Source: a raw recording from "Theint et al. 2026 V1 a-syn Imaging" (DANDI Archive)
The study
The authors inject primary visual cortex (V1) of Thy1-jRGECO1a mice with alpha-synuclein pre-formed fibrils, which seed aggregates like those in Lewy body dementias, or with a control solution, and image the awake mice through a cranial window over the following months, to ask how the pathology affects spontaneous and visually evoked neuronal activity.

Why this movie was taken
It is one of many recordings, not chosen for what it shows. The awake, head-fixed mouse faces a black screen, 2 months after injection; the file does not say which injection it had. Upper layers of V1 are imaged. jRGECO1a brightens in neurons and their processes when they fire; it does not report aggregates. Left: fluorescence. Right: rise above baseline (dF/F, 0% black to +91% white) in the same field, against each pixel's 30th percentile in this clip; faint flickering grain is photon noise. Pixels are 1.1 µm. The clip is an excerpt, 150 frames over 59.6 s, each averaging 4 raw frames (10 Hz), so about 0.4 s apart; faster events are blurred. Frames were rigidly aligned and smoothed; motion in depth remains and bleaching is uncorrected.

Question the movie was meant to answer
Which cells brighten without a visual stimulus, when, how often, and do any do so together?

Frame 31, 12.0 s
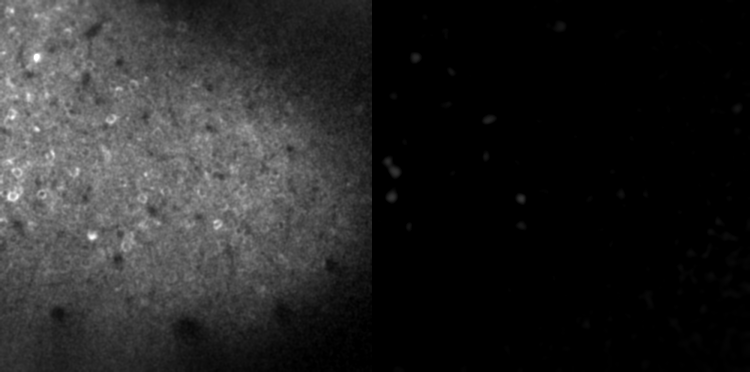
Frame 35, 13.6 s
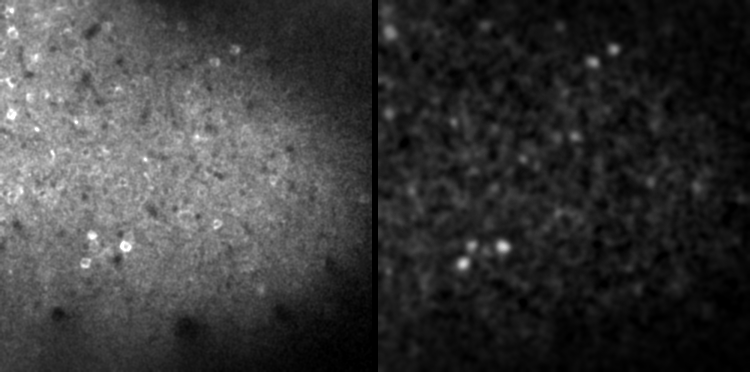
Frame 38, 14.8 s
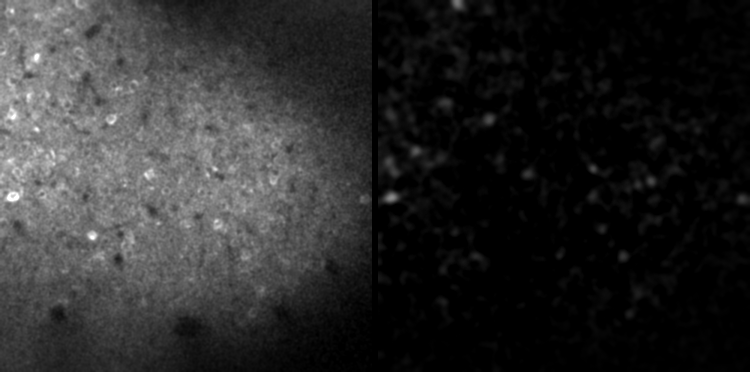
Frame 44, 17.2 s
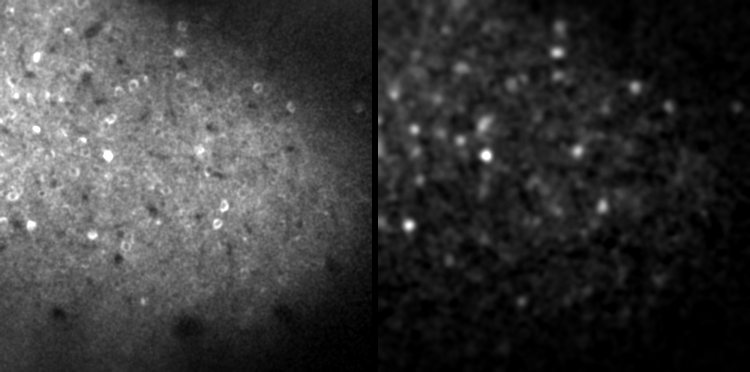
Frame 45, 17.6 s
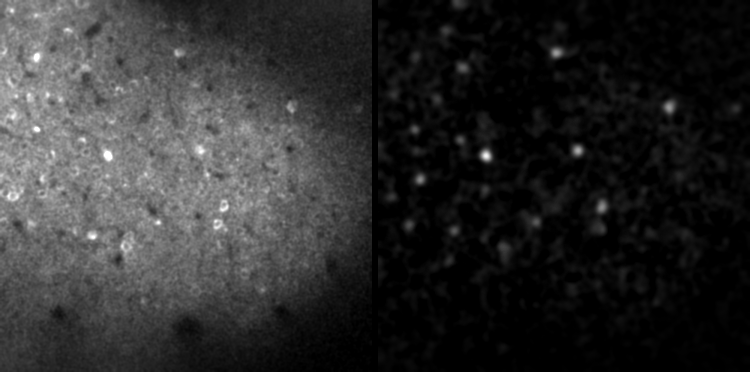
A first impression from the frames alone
A local group tends to fire in or beside network lulls, when most other cells are silent. This group fires at 12.4-13.2 s while neuropil is still low and before the wider tissue recovers. One member stands out at 28.8 s in a sparse frame, one of the touching pair is among the few spots at 33.6 s, and two members are almost the only bright cells at 38.8 s, with neuropil well below its median. Members are inconspicuous in the peak frames at 5.2, 17.2 and 40.8 s, although some are active in the waves at 30.8 and 32.0 s. Other cortical recordings describe neurons that differ in how strongly they follow population activity, so weakly coupled or opposed cells are plausible; that reading is inference here.

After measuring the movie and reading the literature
Neighbouring neurons do not prefer quiet moments
A small cluster of mouse visual-cortex neurons does light up in several quiet moments, but over one minute five of the six cells were lit more often in busy moments than in quiet ones, and only one leaned the other way.

Activity in awake visual cortex rises and falls together, and neurons that fired mainly in the gaps would be worth knowing. The first reader proposed that a cluster of neighbours, including a touching pair, does this. The decisive tests, coupling over the full session and separation of overlapping signals, could not be run: only 60 of 300 s are available.

The flashes exist. In raw fluorescence the cells are rings that brighten in the named frames. Above their surround, several rise in the 12.4-13.2 s lull, one rises 43% at 28.8 s, one of the pair 41% at 33.6 s, and two rise 64% and 41% at 38.8 s, when 2 of 80 sampled cells are active. Local motion is under a pixel.

The tendency does not hold. Five of six cells have more active frames in the highest third of field activity than in the lowest (16 v 11, 19 v 6, 9 v 5, 21 v 8, 2 v 1); one has 3 v 7. Removing the cued frames leaves the same five-to-one split. The cells also answer more strongly at 13.6 s and in the waves near 7, 32 and 52 s. Group activity follows the field weakly and positively (r=+0.10). A planted cell firing only in lulls is detected in 85.5% of runs.

Several measurements speak the other way. All six cells lie below the median wave preference; as a group this is borderline (p=0.06 against random, 0.10 against local groups) and nominally significant without surround subtraction (0.007, 0.012). Removing the frames that prompted the claim weakens it to 0.24-0.26 and 0.05-0.08. Three of six couplings to distant cells are slightly negative. Coupling signs of two cells flip between halves. A group less wave-locked than average is therefore open; a group that prefers lulls is not supported.

Cell B is the exception. It is negatively related to the number of active cells (r=-0.22, 1st percentile of shifts) and ranks low at every subtraction weight. But it was picked by eye, has 17 active frames, has a positive raw correlation, and shifted data yield an equally negative cell somewhere. In 5 of 5 other movies 12-22% of cells also lean to lulls.

The likeliest account, by inference, is selective noticing: lone cells stand out in dark frames, and a short, averaged excerpt makes coincidences look habitual. In the first lull the patch's own neuropil may have recovered early (one episode). Mixed-sign population coupling is known, nearest in PMC6450901; nothing here is established as new. The preprint could not be read, and injection type is unknown, so cause and any link to alpha-synuclein are untested.

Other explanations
1. Group less wave-locked than average, still positive. For: all six below the median index. Against: p=0.06-0.10 at full subtraction, 0.24-0.26 without the cued frames. About 25%; overlaps with the main explanation.
2. Local neuropil recovers first here. For: at 12.4-13.2 s local neuropil is 1.01/0.98/1.02 of median v upper field 0.90/0.91/0.93; group r with it +0.31. Against: one episode; no account of B (r=-0.08) or of 33.6 s, when all regions are about 0.92. About 50% for that episode only.
3. B alone is a soloist or weakly opposed. For: low rank at every subtraction weight, negative in both halves. Against: post hoc, 17 active frames, ordinary as the extreme of many, raw r positive. About 30%, 1 of 6 cells.
4. The group prefers lulls. For: the cued frames. Against: 5 of 6 cells go the other way. About 3%.
5. Motion, depth or display produced the flashes. Against: ring-shaped somata in raw fluorescence, shifts under 1 px, A and F do not brighten with B at 38.8 s. About 3%. Motion in depth is not measured directly.
6. Alpha-synuclein effect: untestable; injection and aggregates unknown.

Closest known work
Nearest opened: PMC6450901, rat motor cortex: population coupling mostly positive, negative for some neurons, stable within a recording. Same: mostly positive with a negative minority. Differs: area, species, electrodes, no cluster.
PMC13171287 (opened): macaque V1/V4 soloists and choristers as a continuum, tested against ON-OFF states. Differs: species, task, spikes.
PMC7224697 (opened): population coupling by two-photon imaging in awake mouse visual cortex. Differs: linked to tuning plasticity.
PMC11934222 (opened): anticorrelated pairs in nonREM sleep, not due to DOWN-state firing. Differs: pairs, sleep, rat frontal cortex.
PMC8643497 (opened): fibril-seeded mice, somatosensory cortex; raised spontaneous activity and whisking-associated correlation; no lull-preferring cells in the passages read.
Okun et al. 2015 (PMC4449271): not available, known here only as cited by the above.
Left as new: nothing established.

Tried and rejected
Lag shifts of -1.6 to +1.6 s for the group and B: no strong peak or trough. Subtraction weights 1, 0.7, 0 and thresholds 0.2, 0.3: lull-wave direction unchanged in A, C, D, E and F; B leans to lulls in every full-clip setting (5 v 6 to 0 v 5), and ties 4 v 4 in one setting without the cued frames. Coupling ranks of A and B fall as the weight falls. Detrending the field trace: same signs. ROI size and place for B: sign stable at a given weight. One uniform gain flicker: rejected, as slopes differ over the field (0.31-1.12), but a partial optical contribution remains, since a steady cell and a vessel shadow follow field F at r 0.73 and 0.74. Following the cells at 1 or 4 months: fields do not match. First motion script failed, repeated in a check.
Could processing produce it? The 60 s excerpt is one fifth of the session and can make a few coincidences look like a habit; 0.4 s averaging blurs onsets, so event tails fall in lulls (38.8 s); the dF/F display makes lone cells conspicuous in dark frames. None made the flashes themselves.
Not run: full-session coupling and source demixing; the data are not available here.

